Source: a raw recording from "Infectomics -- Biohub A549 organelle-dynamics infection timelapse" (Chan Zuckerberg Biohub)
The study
Live A549 human lung adenocarcinoma cells carrying fluorescent reporters are filmed on Mantis, a combined label-free and light-sheet microscope, with Zika virus, dengue virus or no virus. With this marker pair the record lists nine dengue fields (well B4) and nine uninfected fields (well C3); fields of one well can overlap, so they are not independent replicates.

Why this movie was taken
It is one field of a systematic collection following organelles and cell shape during infection; it was not chosen for what it shows and may be uneventful. Dengue virus was used at MOI 5. Top panel: fluorescence, green = H2B (nucleus), magenta = CAAX (plasma membrane). Bottom panel: label-free phase of the same field, one plane. No channel reports which cells are infected. There are 44 frames, 27.9 min apart, from 4.5 to 24.5 h after infection (taking the archive's 'hours post perturbation' as the first frame); 0.201 µm per pixel. Fluorescence is a projection that may not span the cells' whole depth, shown with gamma 0.7 and fixed contrast; the brightest parts can saturate. Bleaching, drift and focus are not corrected.

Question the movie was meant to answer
Do the nuclei, plasma membranes and overall appearance of cells exposed to dengue virus change over this period, and if so how and when, compared with uninfected cells?

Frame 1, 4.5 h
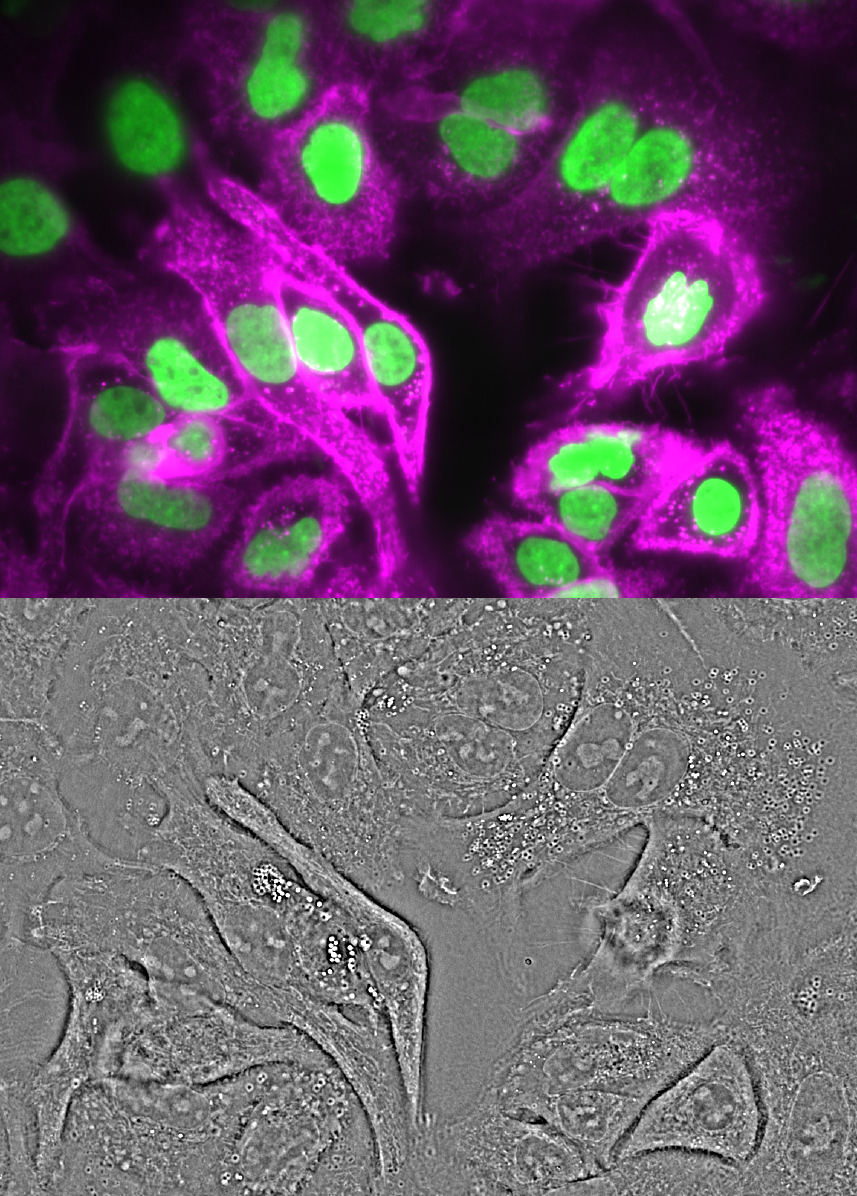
These are A549 cells, a lung epithelial cancer line that spreads as a loose sheet and keeps dividing. H2B is built into nucleosomes, so it reports chromatin and nuclear shape. The CAAX lipid anchor holds its reporter on the inner face of the plasma membrane and, in part, on internal vesicles. Dengue virus is known from other work to enter by endocytosis, fuse from acidified endosomes [PMC3206597] and replicate its RNA on remodelled ER membranes. The movie asks whether that cytoplasmic programme eventually alters nuclei, cell surface or cell shape.

At 4.5 h the population looks largely healthy. Most nuclei are smooth ovals, and phase shows nucleoli inside many of them, as expected of interphase cells; one nucleus below the cell-free gap is ragged and lobed. Spread cells border the gap, where a spindle-shaped cell lies along one edge. Opposite it, bright, lobed chromatin lies in a cell extending thin membrane fibres, and phase shows a rounded body overlapping one side of that chromatin, with straight fibres radiating from it. A cell late in mitosis, held by retraction fibres and with one daughter lying partly out of focus, fits better than a cell entering it. CAAX puncta probably mark endosomes, while the refractile granules in several cells may be lipid droplets or vesicles. Reporter levels vary between cells, probably through expression. Virus is probably being translated with replication starting in infected cells, but nothing here identifies them.

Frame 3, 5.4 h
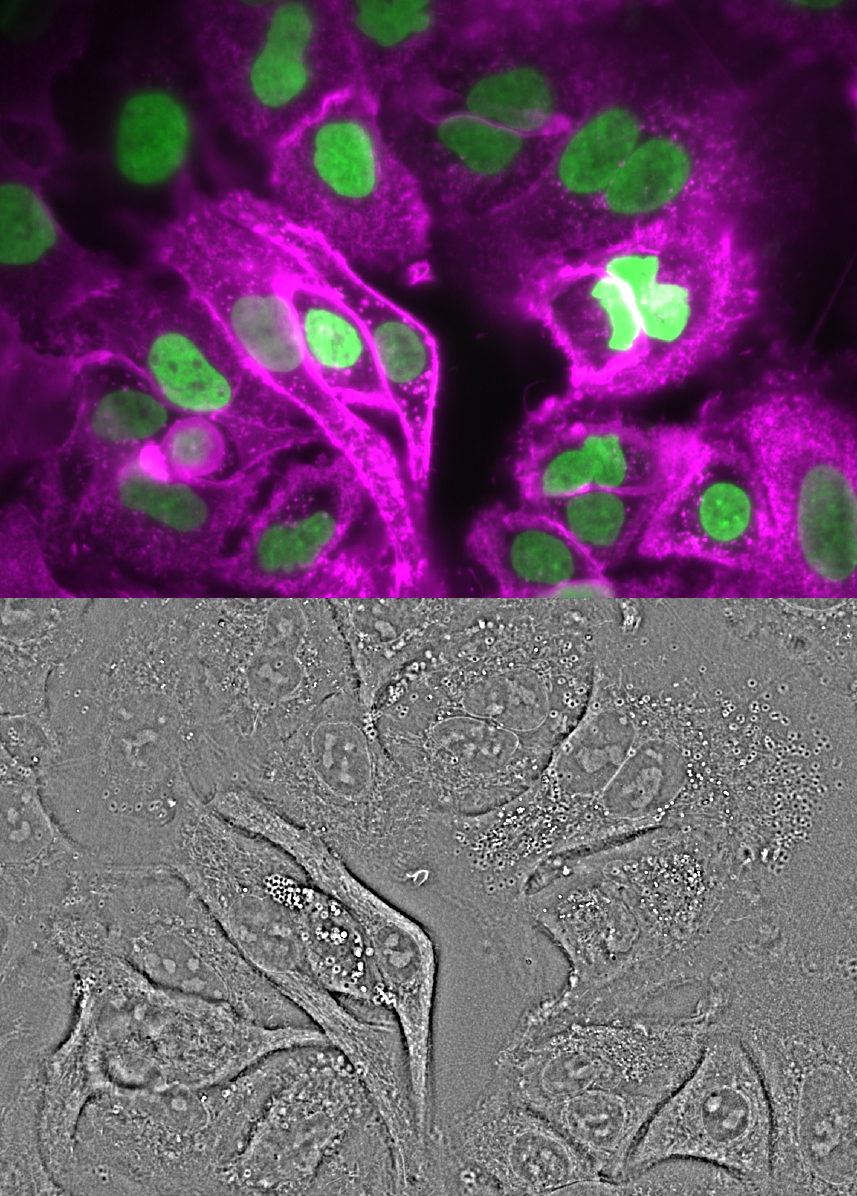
The cell beside the gap has finished dividing. At 5.0 h two strongly H2B-labelled chromatin masses lie on either side of a bright CAAX-labelled boundary, where two newly formed, apposed plasma membranes add their signal. By 5.4 h the daughters have flattened and spread, and the fine fibres, which were probably retraction fibres, are largely gone. The daughters' lobed nuclei fit chromatin that is still decondensing as nuclear envelopes reform, although irregular segregation is possible. Exposure to virus has not stopped this cell from dividing, but its infection status is unknown.

Below the gap, a flat cell that is not dividing also carries a nucleus with several lobes, so a lobed outline here need not mean a recent division or a viral effect. In the left-hand cluster, a small body with weak H2B has become a smoother sphere ringed by CAAX, possibly a dying or engulfed cell. Most other nuclei keep their shapes and nucleoli; uninfected fields lose H2B signal at nearly the same rate, so the broad dimming is mainly bleaching.

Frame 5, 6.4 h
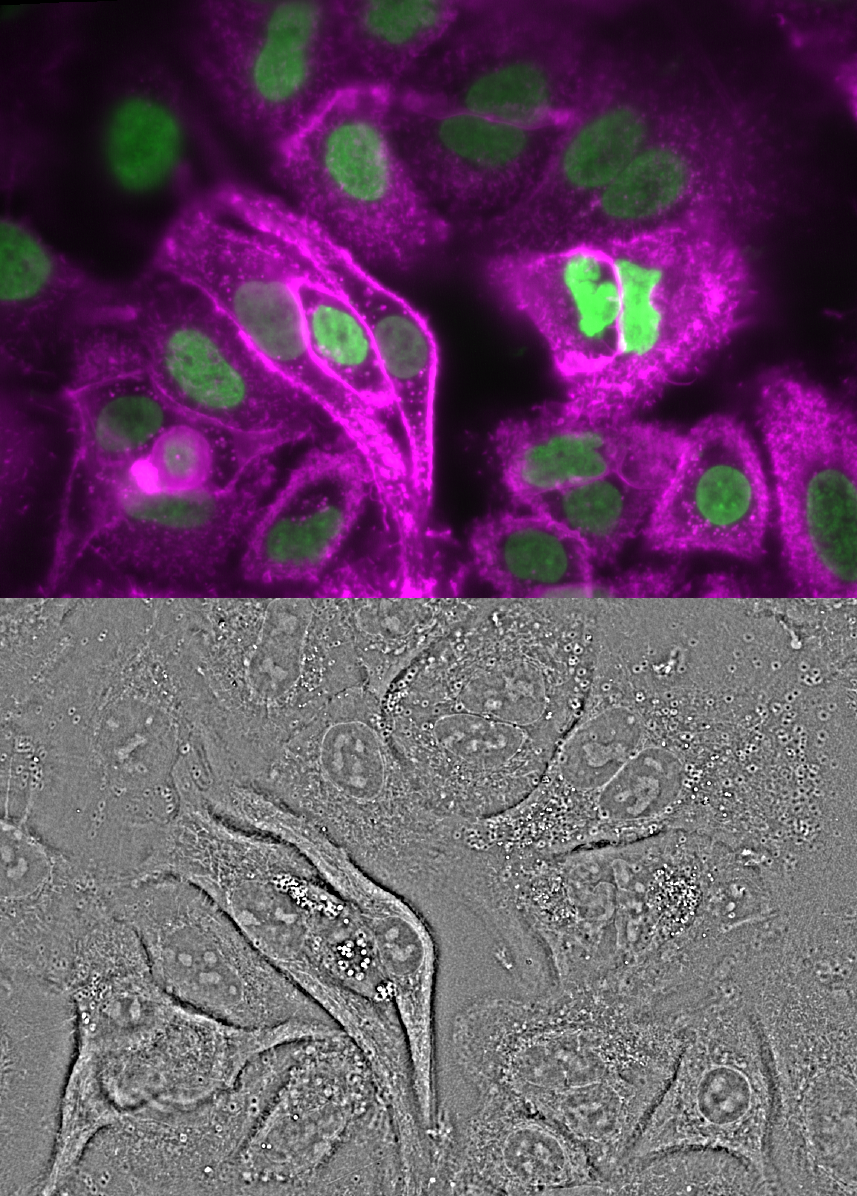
The two daughters are re-entering interphase and settling as flat neighbours. Their nuclei turned to lie side by side by 5.9 h, and the CAAX-rich boundary between them has since become thinner and straighter, as expected if the folded, apposed membranes are being drawn out into an ordinary cell-cell contact. Phase now shows denser bodies inside both nuclei, probably nucleoli reassembling as ribosomal transcription resumes. Yet an hour or more after division the nuclei remain lobed and angular, especially the one nearer the gap, so incomplete decondensation is a weaker explanation; irregular envelope reassembly or mechanical squeezing are alternatives.

The daughter nearer the gap spreads a thin lamella into it. Below, another cell pushed out a curved, CAAX-labelled protrusion at 5.9 h that is gone by 6.4 h, so edge motility, probably actin-driven, is active. The multilobed nucleus below the gap draws in toward a single flat oval, so some irregular nuclei here are reversible. The CAAX-ringed body persists without fragmenting. Other nuclei look unchanged apart from continued dimming, with no recognisable virus-induced change.

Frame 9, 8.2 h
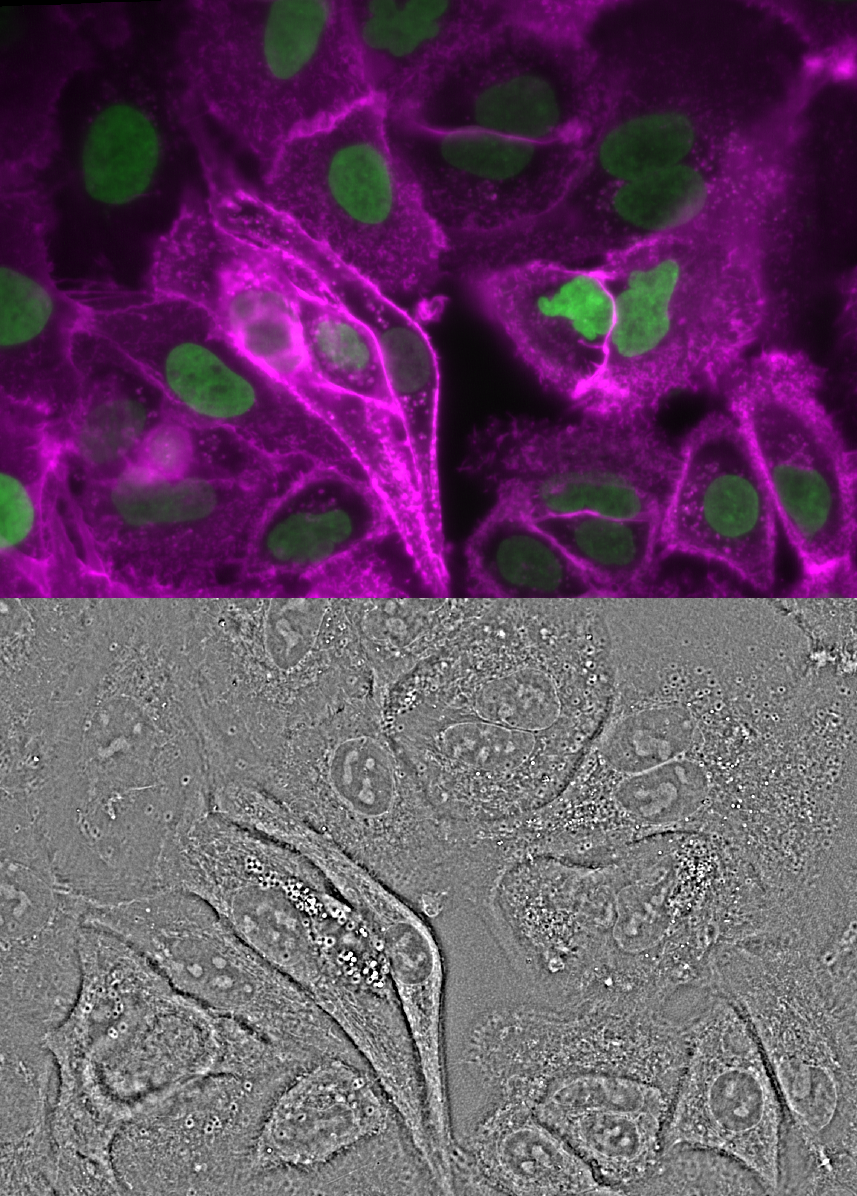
A second cell has divided, so the population is still cycling. At the field edge, a cell that was flat with an intact nucleus at 6.4 h had rounded by 6.8 h, its chromatin aligned in a metaphase plate and retraction fibres anchoring it to the substrate. By 7.3 h separated chromatin masses lie on either side of a CAAX-rich boundary. One daughter has since flattened, and its nucleus is already nearly smooth and oval.

That quick recovery suggests the first pair's persistent lobes are specific to that division, perhaps from missegregation or faulty envelope reassembly. Its gap-side nucleus grows more knobbly and compact, while its sister expands and dims, consistent with decondensation.

In the spindle-shaped cluster, refractile granules spread toward a neighbouring nucleus, and CAAX brightens around that nucleus by 8.2 h. The granule-bearing cell may be sliding over its neighbour, although internal membrane accumulation is possible. This cannot be attributed to dengue from one field.

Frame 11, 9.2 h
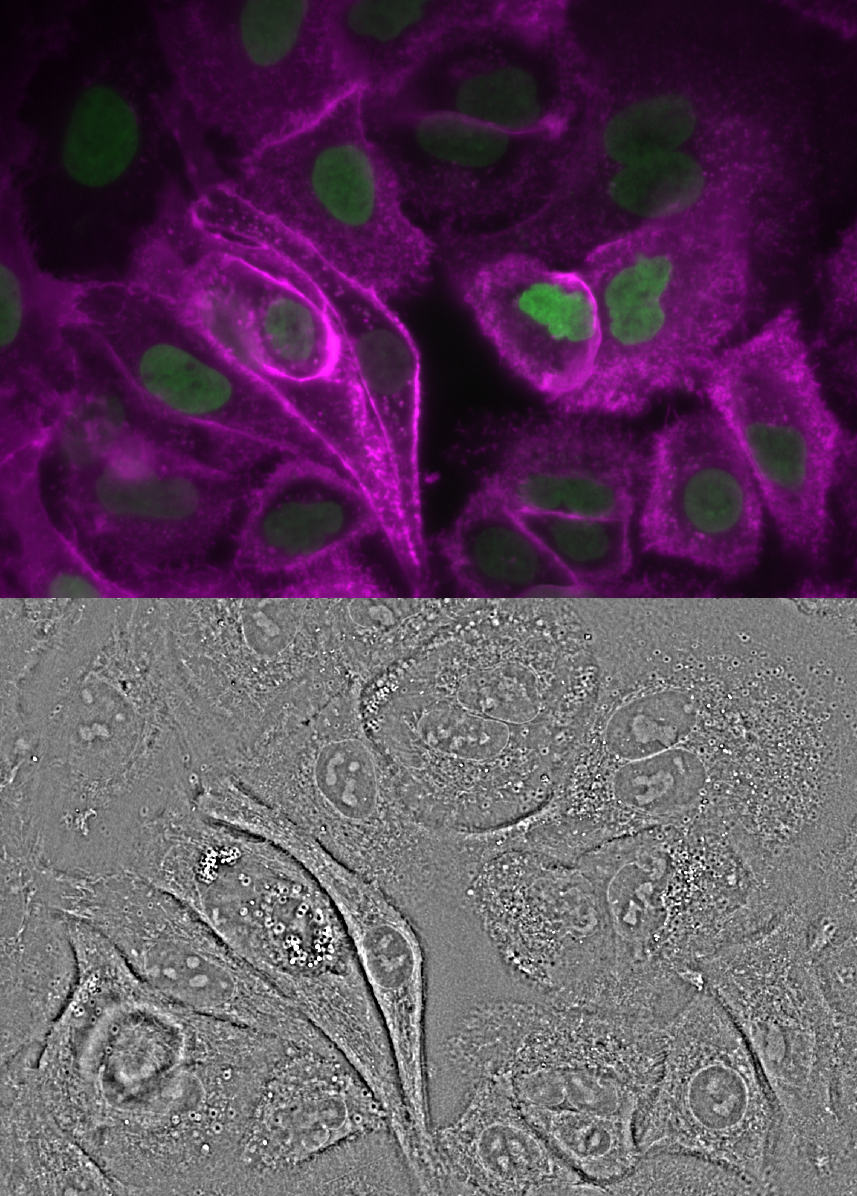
In the spindle-shaped cluster, the granule-bearing cell appears to be drawing its body into a compact oval. The CAAX haze around the neighbouring nucleus breaks up by 8.7 h and largely clears by 9.2 h, while a sharp CAAX-rich rim now encloses the other nucleus, as expected if membrane is seen edge-on or overlapping at a thicker margin. This fits a cell sliding over its neighbour and weakens the idea of internal membrane accumulation. Its refractile granules separate into two groups at opposite ends of the oval, so organelles are being rearranged along with the cell body.

The gap-side daughter also looks rounder, its contact bowing toward its sister. Its nucleus stays compact and knobbly, with no chromatin fragmentation to indicate apoptosis. In the left-hand cluster, a broad phase contour tightens into a ring near the CAAX-ringed body, perhaps a cell contracting above the sheet or engulfed material. Most other nuclei remain smooth, with nucleoli. These local changes cannot be assigned to dengue; the general dimming probably reflects bleaching or focus.

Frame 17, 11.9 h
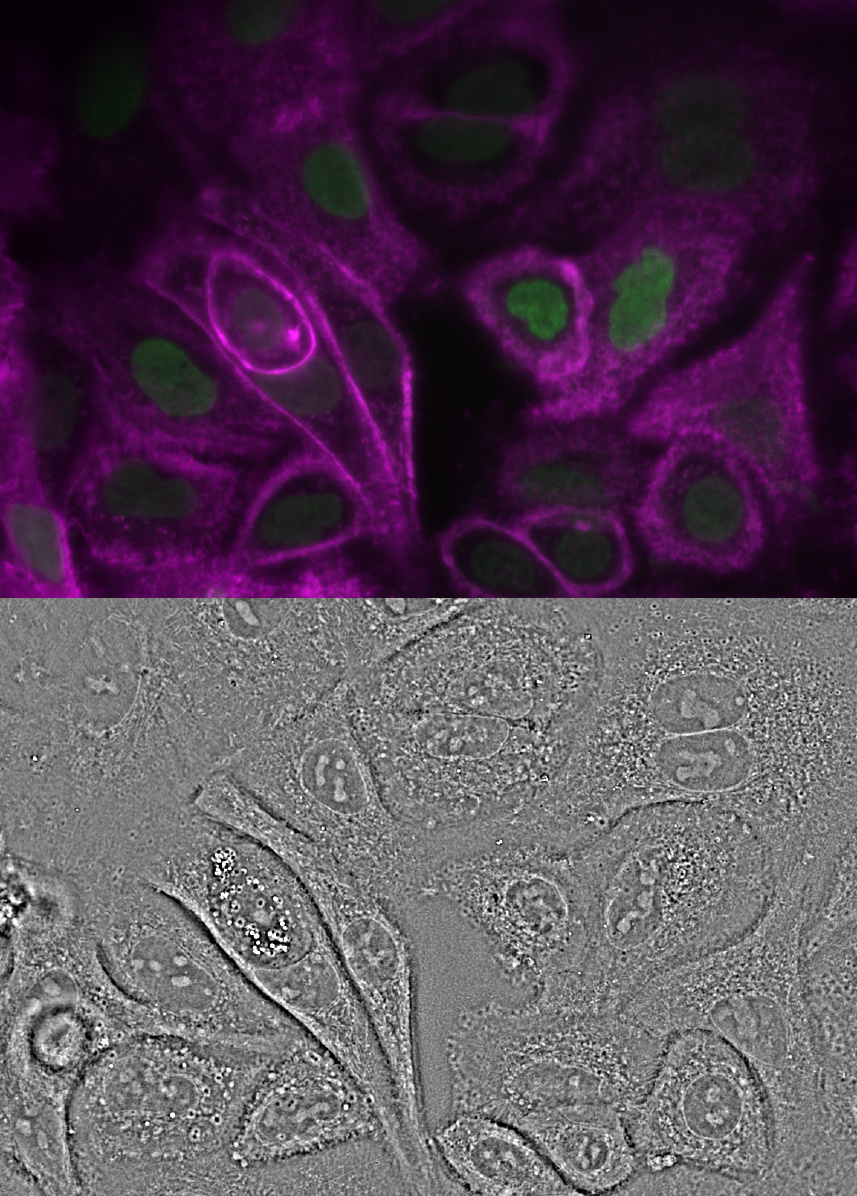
In the spindle-shaped cluster, the granule-bearing cell now looks enclosed by its neighbour, a cell-in-cell arrangement resembling entosis. Its CAAX rim thickens and folds at one end by 10.1 h, closes by 10.5 h, then smooths into a thin oval surrounding its nucleus and refractile granules. The neighbour's nucleus, with nucleoli, emerges beside this oval as if pushed aside, and looks like a half-moon against it at 11.0 h, recalling the crescent-shaped outer nucleus of entosis [PMC10907354]. A projection and one phase plane cannot exclude a cell lying above or below. The enclosed nucleus is not fragmented; a CAAX focus beside it may be endosomal or folded membrane.

The first clear death also falls here. At the left edge a flat cell kept an even, H2B-labelled nucleus until 10.5 h, had shrunk into refractile blebs with trailing CAAX fibres by 11.0 h, and had small, rounded H2B pieces beside the blebs at 11.5 h, consistent with apoptosis, though most of the cell is out of view.

The gap-side daughter's nucleus has become rounder and smoother, with visible nucleoli, so its lobes were probably slow recovery from division. It covers only about half the area of its sister's nucleus, about 110 against 200 µm², so unequal segregation remains possible, as does a difference in spreading. Below the gap, two cells tighten into sharply CAAX-outlined ovals, suggesting retraction. None of this identifies infection; the dimming matches uninfected fields.

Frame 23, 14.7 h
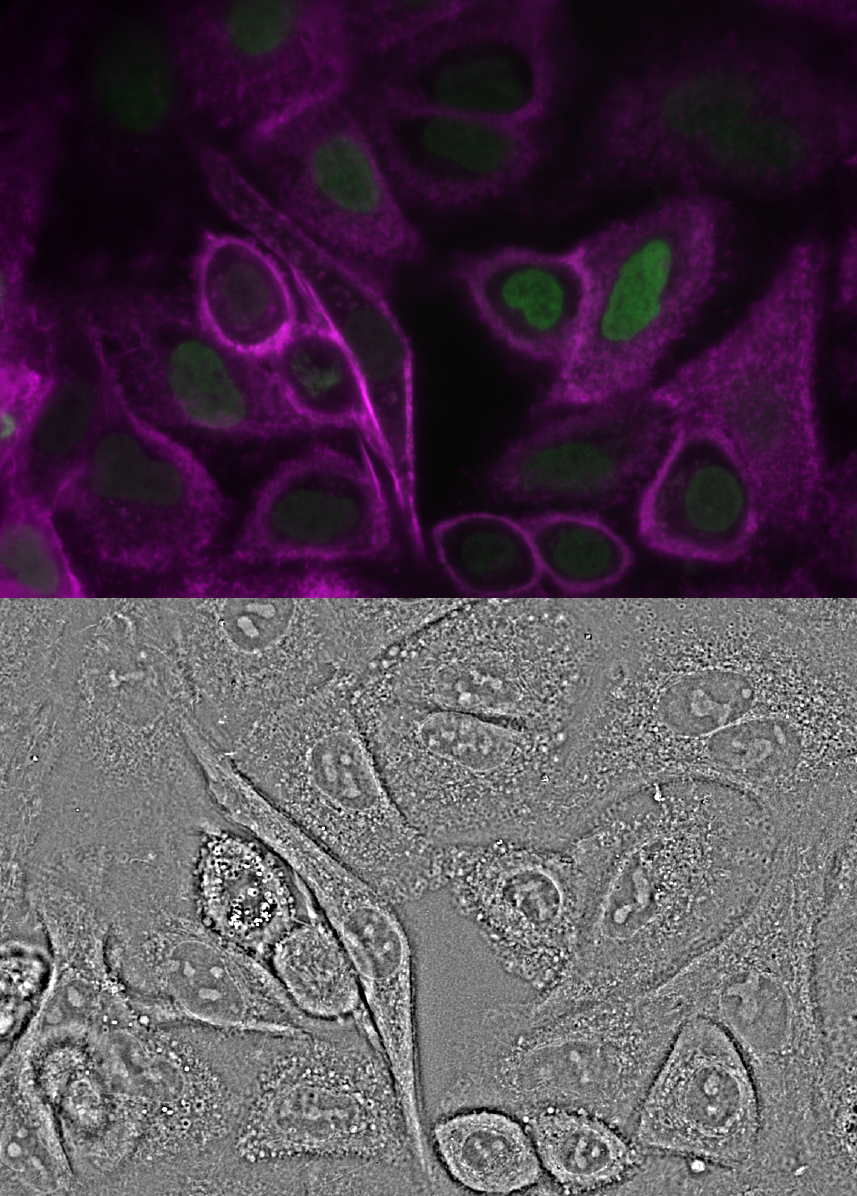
The outer cell of the cell-in-cell pair is entering mitosis, and the enclosed cell now appears to be outside it. The outer cell stays long, with an even nucleus, until 13.8 h; at 14.3 h its H2B turns patchy as chromatin begins to condense. By 14.7 h it has rounded, phase no longer resolves nucleoli, and irregular chromatin clumps without an aligned plate suggest prometaphase. Mitotic rounding, driven in other cells by cortical actomyosin and osmotic swelling, probably drew its body away from the inner cell, which now sits beside it with its own CAAX rim, an intact nucleus and granules. Release from entosis is possible, as a minority of internalised cells escape alive in other lines [PMC10907354], but so is a cell that only lay above or below, so enclosure is now less certain.

At the left edge, the blebs of the dead cell draw into a tight, CAAX-rich body, and compact H2B-rich chromatin lies beside it from 13.8 h, probably its remains although the edge hides part of it. The ringed body nearby becomes irregular. Below the gap, two cells stay rounded without condensed chromatin, so this is retraction rather than mitosis. None of this identifies infection.

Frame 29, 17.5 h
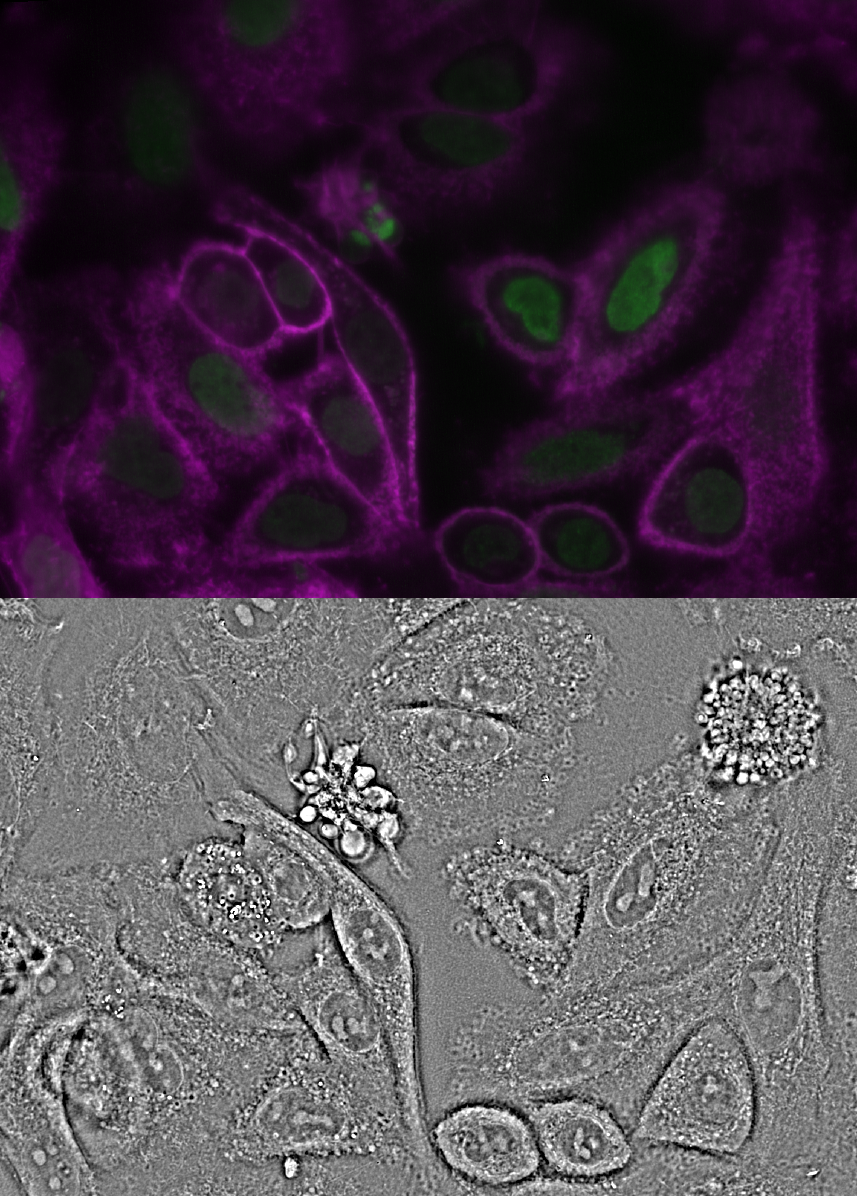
The rounded cell beside the granule-bearing cell completed mitosis, while two other cells died. By 15.2 h it had become two CAAX-outlined daughters with even, reformed nuclei, confirming mitosis. The upper daughter pressed against the granule-bearing cell, and their curved contact straightened by 17.1 h as the two cells shaped each other; the lower daughter elongated, with nucleoli visible by 17.5 h.

A cell above the spindle-shaped one, flat until 15.7 h, had detached and blebbed by 16.1 h, leaving thin CAAX fibres. Its chromatin then condensed at one side and broke into H2B-rich clumps as the blebs enlarged, a sequence typical of apoptosis, probably caspase-driven. Toward the opposite field edge, a flat, probably binucleate cell collapsed into a blebbing ball between 16.6 and 17.1 h. Its death mode is less certain because no chromatin fragments are resolved.

Dengue virus increased the share of dying A549 cells in other work [PMC3817122]. Three uninfected fields filmed and bleached alike show no such collapse, which makes light or ordinary turnover alone a weaker explanation; but they come from one other well, so a difference between wells remains possible and no dying cell can be called infected.

